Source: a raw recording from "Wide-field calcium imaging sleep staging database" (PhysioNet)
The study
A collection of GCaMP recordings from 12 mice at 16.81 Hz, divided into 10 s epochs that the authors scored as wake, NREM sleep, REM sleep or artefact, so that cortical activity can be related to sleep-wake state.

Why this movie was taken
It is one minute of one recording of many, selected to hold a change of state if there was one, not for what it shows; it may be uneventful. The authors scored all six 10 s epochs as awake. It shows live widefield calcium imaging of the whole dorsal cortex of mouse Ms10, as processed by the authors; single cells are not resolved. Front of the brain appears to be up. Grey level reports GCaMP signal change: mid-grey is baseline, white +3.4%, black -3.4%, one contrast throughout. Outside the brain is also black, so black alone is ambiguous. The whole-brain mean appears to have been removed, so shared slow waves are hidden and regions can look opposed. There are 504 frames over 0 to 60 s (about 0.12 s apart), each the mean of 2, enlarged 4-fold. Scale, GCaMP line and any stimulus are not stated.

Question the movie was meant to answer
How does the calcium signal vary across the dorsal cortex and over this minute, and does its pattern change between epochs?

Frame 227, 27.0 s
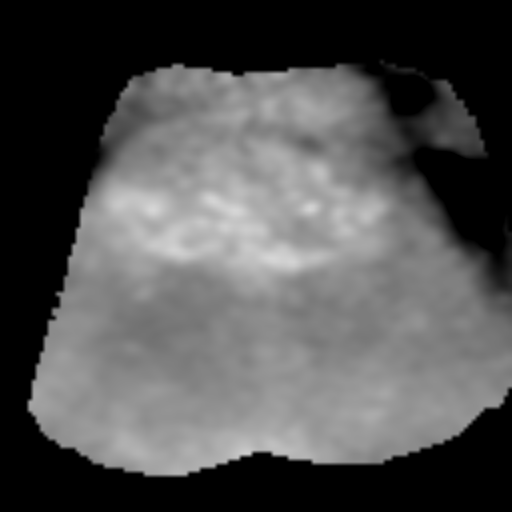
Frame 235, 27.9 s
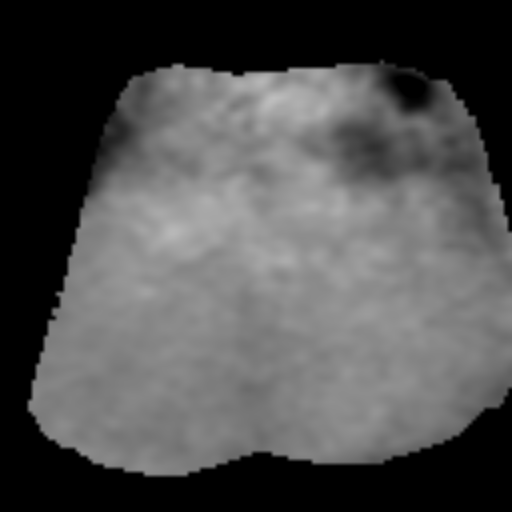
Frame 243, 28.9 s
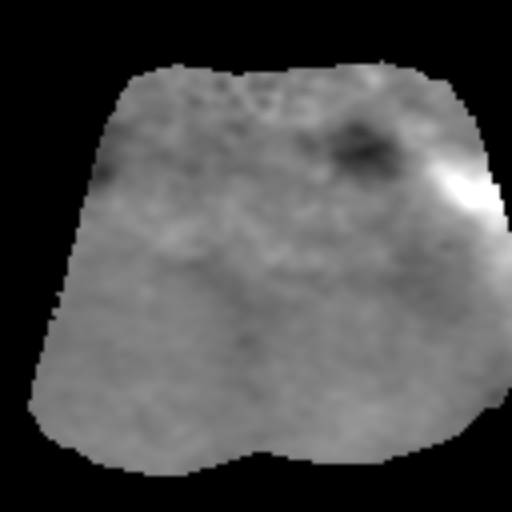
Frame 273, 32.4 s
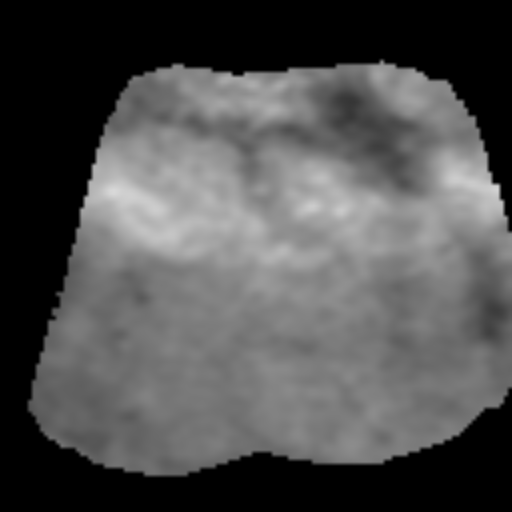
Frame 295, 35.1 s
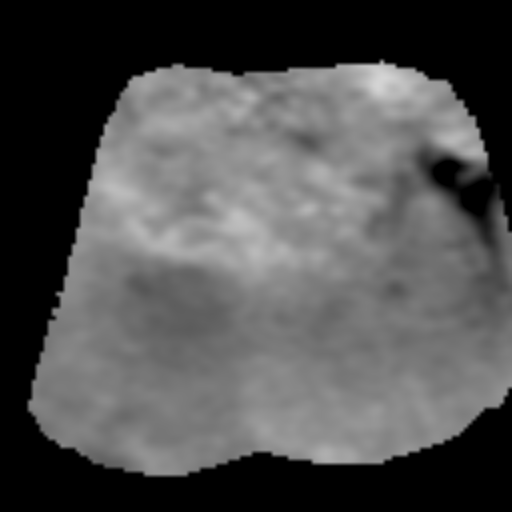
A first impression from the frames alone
The one-sided wedge may be bilateral, with most of its mirror partner outside the field. Frames: the midline is off-centre, so the field reaches much further laterally on the wedge side. Most of the mirror image of the wedge would fall outside the opposite mask edge. The opposite frontolateral edge does turn black during several large wedges (27.0-27.3, 49.5, 59.6-59.9 s), at about the mirror position of the wedge's frontal and medial fringe. Inference: the missing counterpart, which the notes use to treat the wedge and its flares as one-sided, may partly reflect cropping. A two-sided event suggests jaw or temporal muscle contraction, whole-brain displacement or a shared optical change during movement more than an object over one side. Large wedges without an obvious partner (0.0, 20.0 s) weaken this.

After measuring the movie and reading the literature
Blackout's far-side mirror lies outside the view
A dark patch that repeatedly appears at one side edge of this mouse's brain image has its mirror spot outside the picture, and the visible edge opposite darkened in only 5 of 13 such events, no more than chance allows, so two-sidedness is neither shown nor ruled out.

The decisive test cannot be run: the territory opposite the black wedge is outside the processed image. The first reader was right about that. The symmetry axis sits at x = 63-64 of 128, and at axes of 62-64 with any tilt tried at most 4% of the wedge core mirrors into the mask. If the axis were really at 66, 9-22% would. The lack of a partner is therefore not evidence that the wedge is one-sided.

The second part, that the visible opposite edge darkens with the wedge, is real in the cited frames but not reliable. The left frontolateral edge was dark during 5 of 13 wedges, against 3.1 expected by chance (p = 0.16). Same-time correlation was 0.19 (p = 0.24), and the strip nearest the missing mirror did not follow the wedge (r = 0.07).

Several measurements went the other way. Counted by frames, left darkening was commoner during wedges (32% against 12%, p = 0.046). The left edge followed the wedge by about 0.8 s (r = 0.34), in both halves of the minute, and later onset windows came close to significance (p = 0.058 and 0.06). fc6 showed coupling at zero lag. The derivative test would have caught a simultaneous partner of one tenth the wedge's size, but onset tests were much less sensitive, so a weak delayed link remains possible.

Other minutes of the same mouse were active at the same site (3 of 3), but left-edge coupling returned in 1 of 3 and the 0.8 s lag in none; fc7's left edge rose at onsets. Two other mice had no such wedge. Everything about the wedge thus rests on one animal.

The best reading is a fixed optical artefact at one border of this preparation. That the site is fixed is seen; the cause is untested. Movement is suggested because frame change in the centre and back of the brain rises when the wedge changes, but neural activity could do that too. A two-sided muscle event stays open. Black clipping and removal of the brain mean could distort or hide a partner; two-frame averaging would not produce one.

The record is silent and the source paper was not found. The nearest paper opened describes blurred lateral edges and removal of artefacts, not an intermittent blackout. The practical lesson is modest: mask this corner, and do not use the missing partner as proof of laterality.

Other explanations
1. Two-sided muscle or jaw event with the mirror core hidden, about 20%. For: mirror outside the mask; per-frame excess, lagged link and fc6 coupling; a separate right frontal patch correlates with the left edge in fc7 (0.68), fc6 (0.47), fc1 (0.37). Against: 8 of 13 wedges without left darkening at the time; visible mirror of the r > 0.4 fringe not significantly tied to the wedge (axis 64: r = 0.33, p = 0.07, 7 pixels; axis 66: r = 0.17, p = 0.38, 110 pixels). No muscle record exists.
2. Whole-brain displacement or focus shift, about 12%. For: central frame change rises with wedge change. Against: a rigid shift should reach both edges at once; central texture does not follow the wedge (r = 0.07, p = 0.67). fc6 coupling at zero lag fits this rival. Processed frames cannot measure displacement.
3. Neural or haemodynamic event in lateral cortex, about 5%. Against: clipped black and a sharp fixed border.
4. Mean removal making the left edge dark, about 3%. Brain mean is constant (127.8 +/- 0.67), but removing a dark wedge brightens other pixels; it could hide a weak partner rather than create one.

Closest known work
Nearest opened: PMC8608657 (passages), widefield protocol: lateral edges are out of focus because cortex curves, and artefact components are removed by PCA/ICA. Same: poor lateral optics, artefacts expected. Differs: no intermittent lateral blackout. Left over: only a description of one mouse's fixed lateral blackout and its out-of-view mirror.
PMC9653484 (passages): cortex-wide sleep imaging with global-signal removal; motion judged negligible. No edge events in passages read.
PMC9896098 (passages): mouse optical imaging with brain masks, pixel censoring and global signal regression; roughness higher near field edges. Haemoglobin, no wedge.
PMC11177117 (abstract only): shielded-illumination widefield system; no wedge.
Absence in print is weakly tested.

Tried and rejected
Same-time correlation and partial correlation given the frontal patch: not significant in main. Onset averages in three windows: p = 0.38, 0.058, 0.06 in main; opposite sign in fc7's early window. Visible mirror of the frontal patch: r = 0.29 (axis 64, p = 0.057; axis 66, p = 0.048) in main. Texture amplitude as focus proxy: no relation. My first report overstated sensitivity: the 10% detection holds for the derivative test and a simultaneous proportional partner only. P-values near 0.05 are uncorrected for many tests. Averaging two frames and 4-fold enlargement cannot create a seconds-long edge change, but clipping, the mask, image crop and mean removal can change or hide its size and partner, and one minute limits event counts.

